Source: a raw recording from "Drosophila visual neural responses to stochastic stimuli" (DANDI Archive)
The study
The authors image neurons of the optic lobe's motion-detection circuit in living flies viewing visual stimuli. They alter ion channel expression in single cell types to ask how input timing relates to the speed tuning of motion detection. Mi1 is an excitatory medulla input to the direction-selective T4 cells, which respond to moving light edges.

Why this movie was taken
It belongs to the control set, a female fly with no manipulation listed (Mi1_GC6f), for comparison with flies whose Mi1 cells are altered. One two-photon panel (930 nm excitation) shows GCaMP6f in Mi1 neurons, brighter when calcium rises. The clip runs 0 to 59.69 s, 195 frames, each the average of 4 raw frames (about 0.31 s at the stated 13 Hz; the series header says 3 Hz, taken to be an error), so faster changes are blurred. It is an excerpt (raw frames 6321-7100 of 10105), smoothed by 1 px, with fixed contrast. Frames appear already motion-corrected, which can leave black margins and jumps; bleaching is uncorrected. Stripes or uniform flicker are probably stray stimulus light. What was shown and when is not stored. Scale is not recorded; orientation may be rotated or mirrored.

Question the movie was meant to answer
How does calcium in control Mi1 neurons vary over time during a visual stimulus session, if at all, and where in the imaged field?

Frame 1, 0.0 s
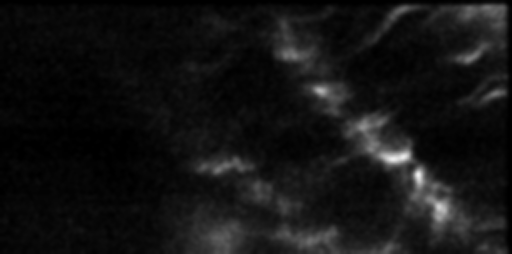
Mi1 neurons are columnar cells of the fly medulla, about one for each point in visual space, so neighbouring cells in a layer map neighbouring parts of the scene. In other work, photoreceptors inhibit L1, and L1's glutamate inhibits Mi1 through a chloride channel. Brightening hyperpolarizes L1 and relieves that inhibition, so Mi1 depolarizes and calcium enters; GABA inputs also help make Mi1 prefer brightening, so L1 is not the whole explanation [PMC6845231]. Mi1 then releases acetylcholine onto T4 dendrites in layer M10 [PMC5435463], where its timing relative to other inputs helps T4 compute direction. Mi1 arbors spread mainly in M1, M5 and M9/10, joined by a thin neurite. This control recording asks how GCaMP6f calcium varies during stimulation when Mi1's channels are unaltered.

Here the Mi1 arbors form a diagonal row of bright clumps, probably terminals or branches of successive columns within one medulla layer. A second, fainter set lies roughly parallel to it, probably another layer of arbors, and thin curved processes on the opposite side of the bright row look like connecting neurites. The layers cannot be named from this frame. GCaMP6f is brightest in a few arbors of the main row, but a single frame cannot separate higher calcium from more indicator or better focus, so this serves only as a baseline for each arbor.

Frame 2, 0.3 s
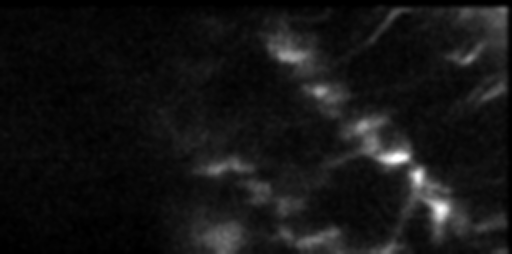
One Mi1 arbor, at the dimmer end of the main row, brightens by about two fifths within this third of a second, probably as calcium enters that one cell. Its nearest neighbour stays the same, so the rise is not a response shared along the row. A small movement through the focal plane happens at the same time: the thin processes beyond the row change shape and partly fade, a faint neurite comes into view at the brighter end of the row, and the arbors there brighten by a tenth or so with it. Movement alone would have to lift one arbor far more than any other, which makes local calcium the better candidate for the dimmer-end arbor, though one step cannot prove it. GCaMP6f signals this brief need not persist into later frames; recurrence would be the better test.

The new view does help with anatomy. This neurite, and a second one that is now easier to follow, run from the bright row toward the fainter set. That supports the idea that the two sets are arbors of Mi1 cells in different medulla layers, joined by thin neurites, although neither can be traced all the way across.

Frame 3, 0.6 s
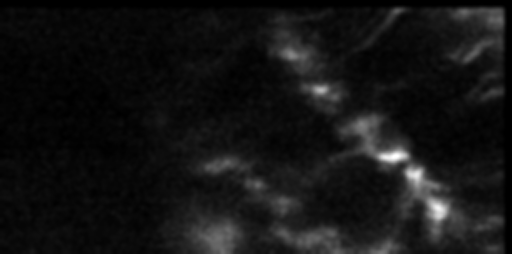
The Mi1 arbor at the dimmer end of the row loses most of the brightness it had just gained, falling by almost a quarter in a third of a second. A rise and fall this fast, in one arbor, is what a short calcium transient reported by GCaMP6f would look like. Uniform brightening of the scene would be expected to raise calcium in neighbouring columns together, and no such shared rise appears along the row.

Tissue movement explains most of the rest. At the other end of the row, the second-to-last arbor changes from a compact oval to a wider, notched shape, the neurite beside it, which ran toward the fainter set, fades to a haze, and thin processes beyond the row are redrawn. Calcium would brighten or dim a branch without changing its outline, so the focal plane is probably cutting these arbors at a slightly different depth. The last arbor there stays bright but broadens, with a slightly lower peak. Averaging over 0.31 s could still hide smaller transients in these cells.

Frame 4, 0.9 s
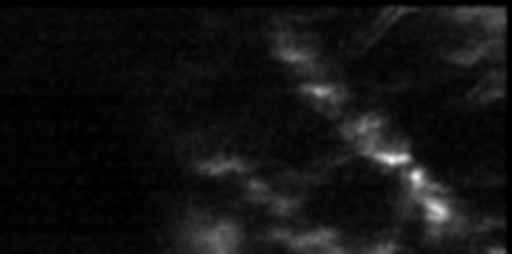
The Mi1 arbor at the dimmer end of the row is back at its starting brightness, so its early rise was brief: up within a third of a second and gone within another two thirds. That time course suits a single GCaMP6f calcium transient in one cell. The other Mi1 arbors show no response that stands apart from movement.

The brain seems to have shifted within this averaging window. The thin processes beyond the main row now appear doubled or smeared, as expected when four raw frames catch the same neurite in slightly different places; a neurite would not split in a third of a second. The second-to-last arbor returns from its notched shape to a compact oval, which supports the earlier reading that its outline changed with the imaged depth. The last arbor lengthens and its peak dips again. Peaks elsewhere along the row and in the fainter set hold steady or soften slightly, more consistent with blur than with calcium falling across columns.

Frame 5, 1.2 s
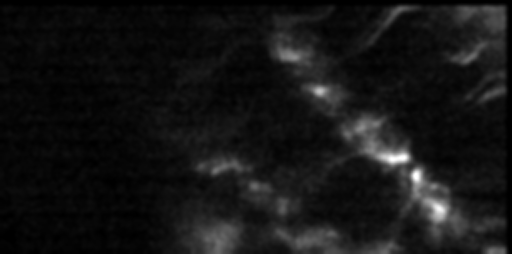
The Mi1 neurons show no new calcium response that can be told from movement, and the brain has probably settled back to a steadier position. The processes beyond the main row, doubled or smeared a moment ago, are single sharp lines again, which supports the earlier reading of movement within the averaging window. The neurite beside the last arbors also reappears, running toward the fainter set, and the curved one from mid-row is easier to follow. Both again suggest links between Mi1 arbors in two layers.

Several arbors along the main row brighten together, by up to about a fifth in the mid-row pair, as neighbouring columns might if the scene brightened. However, the second arbor from the row's dimmer end gains its peak while contracting from a streak to a compact spot, and the thin processes sharpen at the same moment, so recovered focus explains most of the gain. The dimmer-end arbor also rises, by about a sixth, no more than the mid-row arbors do, so this step alone does not mark a second transient there.

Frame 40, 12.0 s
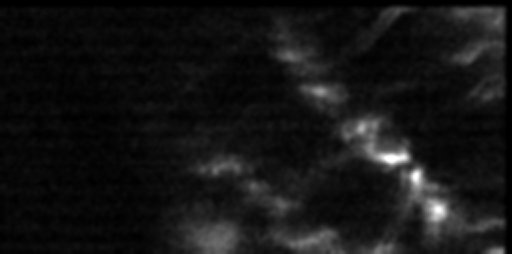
The Mi1 cell at the dimmer end of the row has fired a series of brief calcium transients since 1.2 s and has now gone quiet. Its arbor brightens by about 40 to 70% for one or two frames, peaking near 1.5, 3.1 to 3.7, 6.8, 7.7 and 8.9 s, then stays low from about 9.5 s to this frame. At the strongest, 6.8 s, a very faint ring-shaped arbor continuing the fainter set brightens with it, while the arbors between them do not. Movement should not pick out two distant patches, so this is probably one Mi1 cell whose arbors in two medulla layers share a calcium signal. The present weakness is a pause between transients, not drift in depth.

The other arbors keep much the same pattern: the same few columns near the brighter end of the main row dominate, and the fainter set has barely changed. This stable ranking suggests lasting differences in indicator level, focus or resting calcium. The last arbor swelled and brightened just before this frame, but the adjoining neurite and a clump of the fainter set brightened and subsided with it, as expected from movement.

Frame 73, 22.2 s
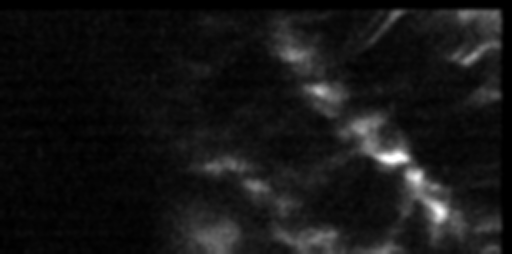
The Mi1 cell at the dimmer end of the row resumes its calcium transients. After a small one at 12.6 s its arbor brightens by about 40 to 60% near 13.8, 16.9, 18.5, 21.2 and 21.8 s, and it is falling from the last of these at this frame. The faint ring-shaped arbor in the other set brightens with most of the larger ones, again as one cell active in two layers would. The weakness at 12.0 s was therefore a pause in activity.

A slower, separate change appears in one middle arbor of the fainter set, which brightens by more than a quarter from about 19.5 s and is still raised now, while the outermost arbor beside it does not change. Because the rise lasts through several cycles of tissue movement, a local calcium increase is plausible, though a slow change in depth is not excluded.

The main row otherwise holds its ranking, with no lasting rise or fall along the whole row. The last arbor alternates between a rounded and an elongated outline while the neighbouring neurite comes and goes, which points to small movements in depth.

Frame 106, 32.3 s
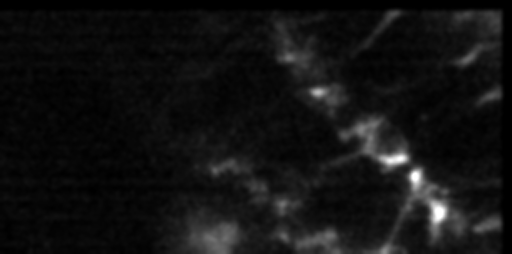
The Mi1 cell at the dimmer end of the row continues to produce brief calcium transients, with its arbor peaking near 24.0, 25.5, 27.7 and 30.2 s, and it has been quiet for about the last two seconds. The faint ring-shaped arbor of the other set brightens with the clearest of these, at 25.5 and 27.7 s. No rise is shared across the columns.

The middle arbor of the fainter set has lost its earlier elevation and now lies below its level before that rise, and the outermost arbor has dimmed by about a fifth since 22.2 s. Most of the main row is lower too, by about a tenth. A slow shift in the imaged plane is likeliest for this broad decline, but lower calcium remains possible.

Within about a second, the last arbor alternates between elongated with its neurite faint or absent, and rounded, brighter and joined by a sharp neurite. Their switching together points to the brain moving through the focal plane. When in focus, the neurite runs from the last two main-row arbors almost to the fainter set. Its forked junction suggests that both clumps may belong to one Mi1 cell, so not every clump need be a separate column.

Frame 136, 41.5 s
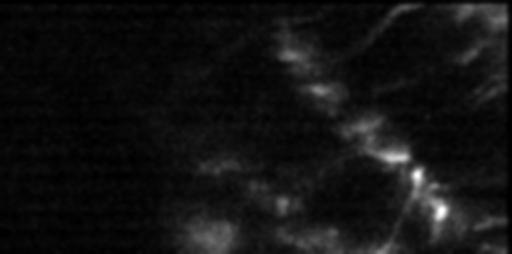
The Mi1 cell at the dimmer end of the row is at its most active so far and then stops. Its arbor brightens by roughly 45 to 65% near 33.2, 34.2, 36.3, 37.8 and 39.1 s, with the faint ring-shaped arbor of the other set rising each time, and it has stayed low since about 39.4 s. The arbors between the two do not follow, so this is probably one cell's calcium, not movement of the whole brain.

The other Mi1 arbors show no lasting calcium change over these nine seconds. When the brain passes through a sharp plane about a second before this frame, the main-row arbors recover at least the brightness they had at 32.3 s. Their softer, dimmer look now belongs to the repeating movement and is not a shared fall in calcium. That recovery also argues against strong bleaching. The outermost arbor of the fainter set is slightly weaker on average, but in the sharp plane it is no dimmer than before.

The neurite by the last arbors stays visible here while the last arbor is dimmer than moments ago, so they probably lie at different depths. A mid-row neurite also meets two neighbouring clumps at one junction, a second hint that one Mi1 cell may form more than one clump.

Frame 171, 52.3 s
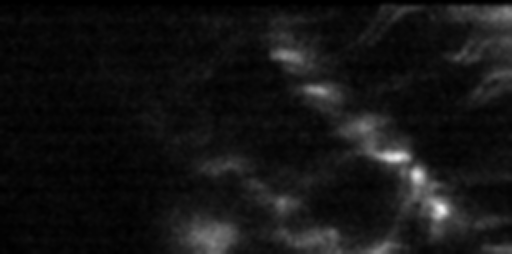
The Mi1 cell at the dimmer end of the row ends a pause of about six seconds with its largest calcium transient yet. Its arbor stays low from 41.5 to about 45.5 s, brightens by about 80% at 46.2 s, then peaks again near 47.4, 48.6 and 49.8 s. The faint ring-shaped arbor of the other set rises with the events at 46.2, 48.6 and 49.8 s. After another short lull the main-row arbor is rising again at this frame, even though the brain is passing through a blurred phase that softens its neighbours; blur would not brighten it.

The other arbors show no lasting calcium change. When the brain passes through its sharpest plane about half a second before this frame, the main-row arbors closely match their 41.5 s shapes and brightness, and the fainter set keeps its pattern. In that plane the neurite by the last arbors becomes crisp and the two arbors beside it tighten, then all blur within a third of a second. The doubled processes now fit movement within the averaging window.

The mid-row neurite also arcs from its two-clump junction toward the fainter set, further supporting a link between layers.

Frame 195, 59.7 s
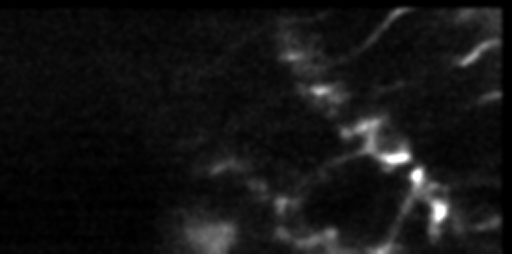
The Mi1 cell at the dimmer end of the row gives its last calcium transients and falls quiet. Its arbor peaks near 52.6, 53.8, 55.1 and 56.3 s, with the faint ring-shaped arbor of the other set rising at the 53.8 and 56.3 s peaks, then stays low from about 57 s. Its weakness now is a pause in activity and not a change of depth.

A different change affects the mid-row arbors. Near 54 s the two neighbouring clumps brighten by about a fifth, together with a process beyond the row and the mid-row neurite, and all stay brighter to the end. The last two arbors and a clump of the fainter set became slightly dimmer over the same period. Opposing changes suggest that the brain settled at a slightly different depth, though a lasting calcium rise in the mid-row cell is not excluded.

Arbors and neurites also sharpen in the last half second. In focus, the mid-row neurite arcs almost unbroken to the fainter set, and the one by the last arbors reaches a clump there. Two such links strengthen the case for Mi1 cells spanning both layers. No transient is shared across the columns, and without stimulus times those of the dimmer-end cell cannot be called visual.

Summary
Mi1 cells carry brightness signals through the medulla to T4 cells. In other work, brightening relieves L1's glutamatergic inhibition of Mi1, with GABA also contributing [PMC6845231], so Mi1 depolarizes, calcium rises and acetylcholine is released. Here, Mi1 arbors form a bright main row and a fainter parallel set, probably in two medulla layers, joined by neurites seen best at 59.7 s.

One Mi1 cell is clearly active. Its arbor at the dimmer end of the main row brightens by roughly 25 to 80% for a frame or two, nearly thirty times in the minute, about every two seconds but irregularly. It is quiet at about 9.5 to 12.3 s, 39.4 to 45.5 s and after 57 s. A faint ring-shaped arbor continuing the fainter set brightens in step with it, while arbors between them change little. Movement of the brain is obvious elsewhere, as at 0.9 s, where arbors and neurites blur and sharpen together, but it accounts for little of this cell's signal. These brightenings are therefore very probably calcium transients in one cell spanning two layers.

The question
Calcium varies over time, most clearly in one place. The dimmer-end cell produces brief transients throughout, in both of its visible arbors. Its neighbours show no comparable transients, so the activity is local to one column. Other changes are slower and less certain: a middle arbor of the fainter set is raised from about 19.5 to 23 s, and the mid-row arbors brighten by about a fifth near 54 s and stay so. Depth could explain either. The brightest arbors reach the top of the display range, so small calcium changes in them could be missed.

Whether vision drives the transients is open. The dark background alternates on a cycle of about 10 s, with stronger flicker near 6 to 11, 16 to 21, 26 to 31, 36 to 41, 46 to 51 and from 56 s, probably stray stimulus light. The transients fall about equally inside and outside these periods and do not lock to their onsets. This argues against a simple response to each period but not against responses to local light changes within the scene.

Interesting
1. Two distant arbors share one cell's transients, and a thin neurite appears to run between them. Calcium may spread, or voltage-gated entry may occur, in both layers at once. I am confident that they rise together and fairly confident that they are one cell. Imaging both at a faster rate would show which leads, and stimulus times would test whether vision drives them.

2. Only one column is clearly active while its neighbours are nearly still. Its receptive field might receive changing light that theirs do not, or it might fire spontaneously. This movie cannot choose. Mapping each arbor's receptive field, and recording in darkness, would.

3. Two other neurites cross between the arbor sets, and each meets neighbouring clumps at a junction. One Mi1 cell may therefore form several clumps, so treating each as a column could overcount cells. I am fairly confident of the links, less of cell identity. Single-cell labelling with a z-stack would test it, and a calcium-insensitive red marker would show whether the slow changes at 19.5 and 54 s are calcium or depth.

